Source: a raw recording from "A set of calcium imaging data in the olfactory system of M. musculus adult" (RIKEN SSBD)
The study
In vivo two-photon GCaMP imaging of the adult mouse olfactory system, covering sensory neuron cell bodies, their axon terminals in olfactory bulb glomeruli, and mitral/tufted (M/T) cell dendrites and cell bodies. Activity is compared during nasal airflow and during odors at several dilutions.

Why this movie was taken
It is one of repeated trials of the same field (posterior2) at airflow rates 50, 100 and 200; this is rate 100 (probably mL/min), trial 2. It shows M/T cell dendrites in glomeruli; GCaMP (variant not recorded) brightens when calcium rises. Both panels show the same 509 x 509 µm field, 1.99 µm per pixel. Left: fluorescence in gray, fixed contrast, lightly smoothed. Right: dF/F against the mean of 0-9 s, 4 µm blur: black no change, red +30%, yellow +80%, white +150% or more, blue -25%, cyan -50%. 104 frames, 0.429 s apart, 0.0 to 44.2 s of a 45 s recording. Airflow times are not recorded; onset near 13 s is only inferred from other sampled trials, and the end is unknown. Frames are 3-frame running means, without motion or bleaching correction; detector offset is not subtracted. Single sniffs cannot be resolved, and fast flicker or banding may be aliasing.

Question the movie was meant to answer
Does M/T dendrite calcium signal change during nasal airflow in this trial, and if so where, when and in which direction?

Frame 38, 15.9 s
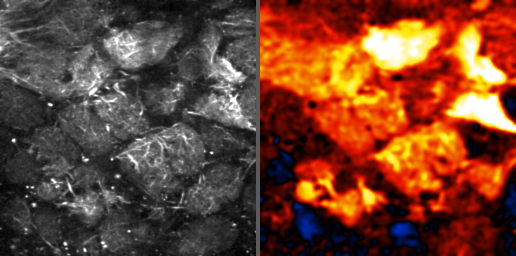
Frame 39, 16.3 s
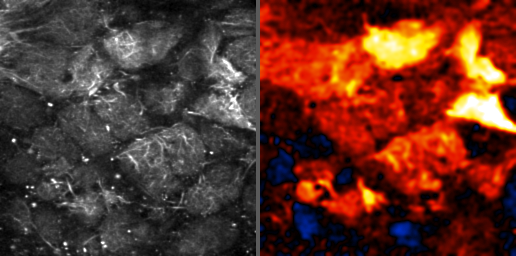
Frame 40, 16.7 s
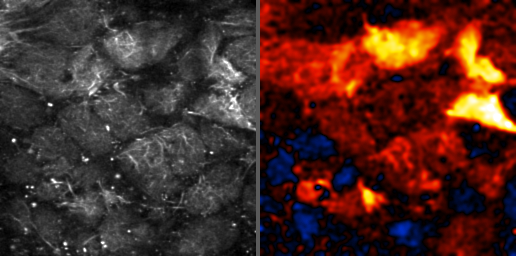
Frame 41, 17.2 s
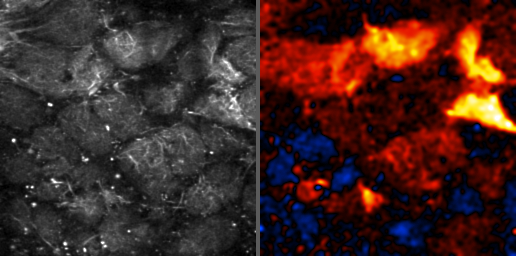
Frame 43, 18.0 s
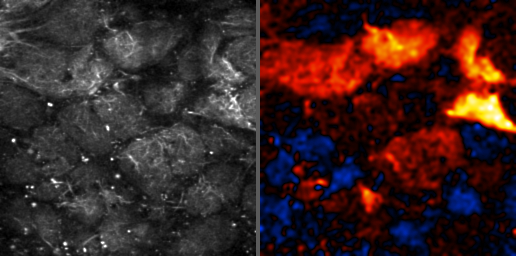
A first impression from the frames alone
M/T tuft is suppressed during the response, then bursts at the moment the sustained tufts collapse. Seen: the oval tuft falls about 10% below its mean near 15-16 s, when most of the field is strongly excited. It then brightens as a whole glomerulus to about 45% at 24.0 s and about 80% near 25 s, and fades by about 33 s. It is the only strong late response. Earlier notes found the same timing, within a frame, in all six trials, including a rate-50 trial where the other tufts' sustained response is nearly absent. That argues against a spontaneous burst and against release from those tufts alone. Inference: this is an airflow-off glomerulus, driven either by off-responding sensory axons or by post-inhibitory rebound. Off responses are known for odors; one to clean airflow would be less expected.

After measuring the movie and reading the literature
A glomerulus that lights up when airflow likely stops
In one mouse's smell center, one cluster of nerve endings dims slightly after air starts flowing through the nose and lights up strongly about ten seconds later, when the air has probably just stopped, in all six recordings examined, but the time the air stopped was not recorded.

The tests that would settle the cause are missing: no valve log, no change of pulse length, no scrubbed air, no sensory axons. What follows separates what is seen from what is guessed.

Seen. One small oval glomerulus at the lower left dims by 6-11% when most of the field lights up near 14 s. Near 24 s it brightens as a whole, to 77-98% above baseline, then fades over six to eight seconds. This happens in 6 of 6 trials, two each at rates 50, 100 and 200, with the region defined in only one of them. It is the only patch with a clear step in every trial. Drift is 0.6 px or less, surroundings keep their texture, and dip and burst survive subtraction of the surrounding ring. The 3-frame averaging smears edges by about 0.4 s but cannot make a burst of several seconds.

The first reader's wording needs narrowing. The glomerulus stays suppressed to the end only at rate 200 (2 of 2). At rates 50 and 100 (4 of 4) it is already above baseline before the burst.

Inferred. Airflow probably ends near 23.5 s, because at rates 100 and 200 a sustained tuft collapses together with the burst (4 of 4). At rate 50 that tuft is already nearly quiet (2 of 2), which argues against release from the visible tufts alone but also removes the independent marker of airflow end. A fixed ten-second delay remains possible.

Mechanism is untested. Release from inhibition over an ongoing drive is my leading guess, since the level before the burst falls with rate in 6 of 6 trials. Against it, the early dip is the same size at all rates, and the raw step is no larger at 200 than at 100. Pure rebound fares worse: the glomerulus is not below baseline beforehand in 4 of 6 trials; a more suppressed region rises only weakly and late; others rise with little suppression. Off-responding sensory axons, or an odor or pressure transient as the pump stops, remain open.

Nearest known. PMC13066794 (opened) shows off responses after odors in mouse mitral/tufted glomeruli; PMC3578271 shows by varying duration that some juxtaglomerular cells answer odor offset. PMC3027679 shows clean airflow driving 12 of 45 rat mitral cells. I found no report of a burst when nominally clean airflow stops, but the probable source, Iwata and colleagues 2017, could not be read and may plot this field. What is left as new is the airflow-only stimulus in one glomerulus of one field. I class it as a new case of a known kind.

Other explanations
1. Off-responding sensory axons (pressure or flow release), about 30%. For: abrupt, whole glomerulus, step persists at rate 50 where visible neighbors are quiet (2 of 2). Against: nothing measured; axons not imaged here.
2. Pure post-inhibitory rebound, about 10%. For: a dip in 6 of 6. Against: above baseline before the burst in 4 of 6 trials; dip depth barely varies and does not predict step (r = -0.52, n = 6). Other regions: (140,230) was suppressed in 6 of 6 and rose only +0.15 to +0.54, peaking at 28-32 s; (207,205) fell below baseline at rates 50 and 100 (4 of 4) and rose to 0.2 at most; (250,105) and (115,228) had little sustained suppression yet rose late in 6 of 6. These ROIs were hand placed.
3. Odor trace, backflow or pressure transient from the pump or valve, about 20%. For: no log, no scrubbed-air control; the slow rise is largest at the lowest flow. Against: only one patch in the field responds strongly. Not excluded.
4. Fixed delay of about 10 s after onset, independent of airflow end, about 15%. For: pulse length never varies. Against: coincides with tuft collapse in 4 of 6.
5. Spontaneous event, motion, focus, scattered light or display processing, under 2%. Against: 6 of 6 at the same time, survives ring subtraction, surround texture stable.
Mechanism shares (35, 30, 10, 20%) and the timing rival (15%) are separate questions and do not sum.

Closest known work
Nearest: PMC13066794 (opened). Mouse mitral/tufted glomerular dendrites, calcium imaging, 5 s odors: distinct glomeruli respond after odor offset, ON and OFF patterns are anticorrelated, and rebound after suppression is mentioned. Same: compartment, method, off class. Differs: odors injected into an airstream, not airflow stopping. Left as new: an off-type burst in a trial series labeled airflow only, at three flow rates, in one glomerulus. Here the on-peak and off maps are only weakly to moderately anticorrelated (Spearman -0.14 to -0.56, overlapping noise); sustained-response and off maps show no consistent relation (-0.16 to +0.21).
PMC3578271 (opened): juxtaglomerular OFF cells whose latency follows odor duration; 4 of 7 inhibited neurons rebound. Has the duration test missing here; other cell type, odors.
PMC3027679 (opened): rat, deodorized nasal airflow, 12 of 45 mitral cells air-sensitive; no airflow-off burst in passages read; electrophysiology.
PMC13116878 (opened): cites airflow responses in about 50% of axon glomeruli and 80% of mitral glomeruli; no off response in passages read.
PMC8691435 (opened): bee antennal lobe, clean air excites and inhibits glomeruli; no off burst in passages read.
PMC8059884, PMC7378796, PMC11908152 (opened): odor input dynamics, sniff locking, odor suppression; no airflow-off case in passages read.

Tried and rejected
- Drift, focus, duplicated frames: rejected, with the unexplained bead value of 0.85 in the main movie only.
- Chance step: rejected.
- Scattered light from neighbors: dip and burst survive ring subtraction, 6 of 6.
- Partial event in a single dendrite: rejected, all quadrants respond.
- Rebound as the whole cause: not supported.
- Release from the visible sustained tufts alone: not supported by the two rate-50 trials; tufts out of plane not tested.
- My own earlier claim that inhibition and step scale with rate throughout: narrowed after a check.
- Whole-field inverted afterimage: strongly excited patches return near baseline, not below it.
- Averaging: frames are 3-frame running means, so edges are smeared by up to about 0.4 s and sniffs are lost. This cannot create a burst lasting several seconds or a dip of about 2 s, but it makes sub-frame latency differences, including the 0.1-0.4 s delay at rate 200, unreliable. The dF/F baseline (0-9 s) and the display offset change percentages, not the sign or timing. One focal plane was imaged.

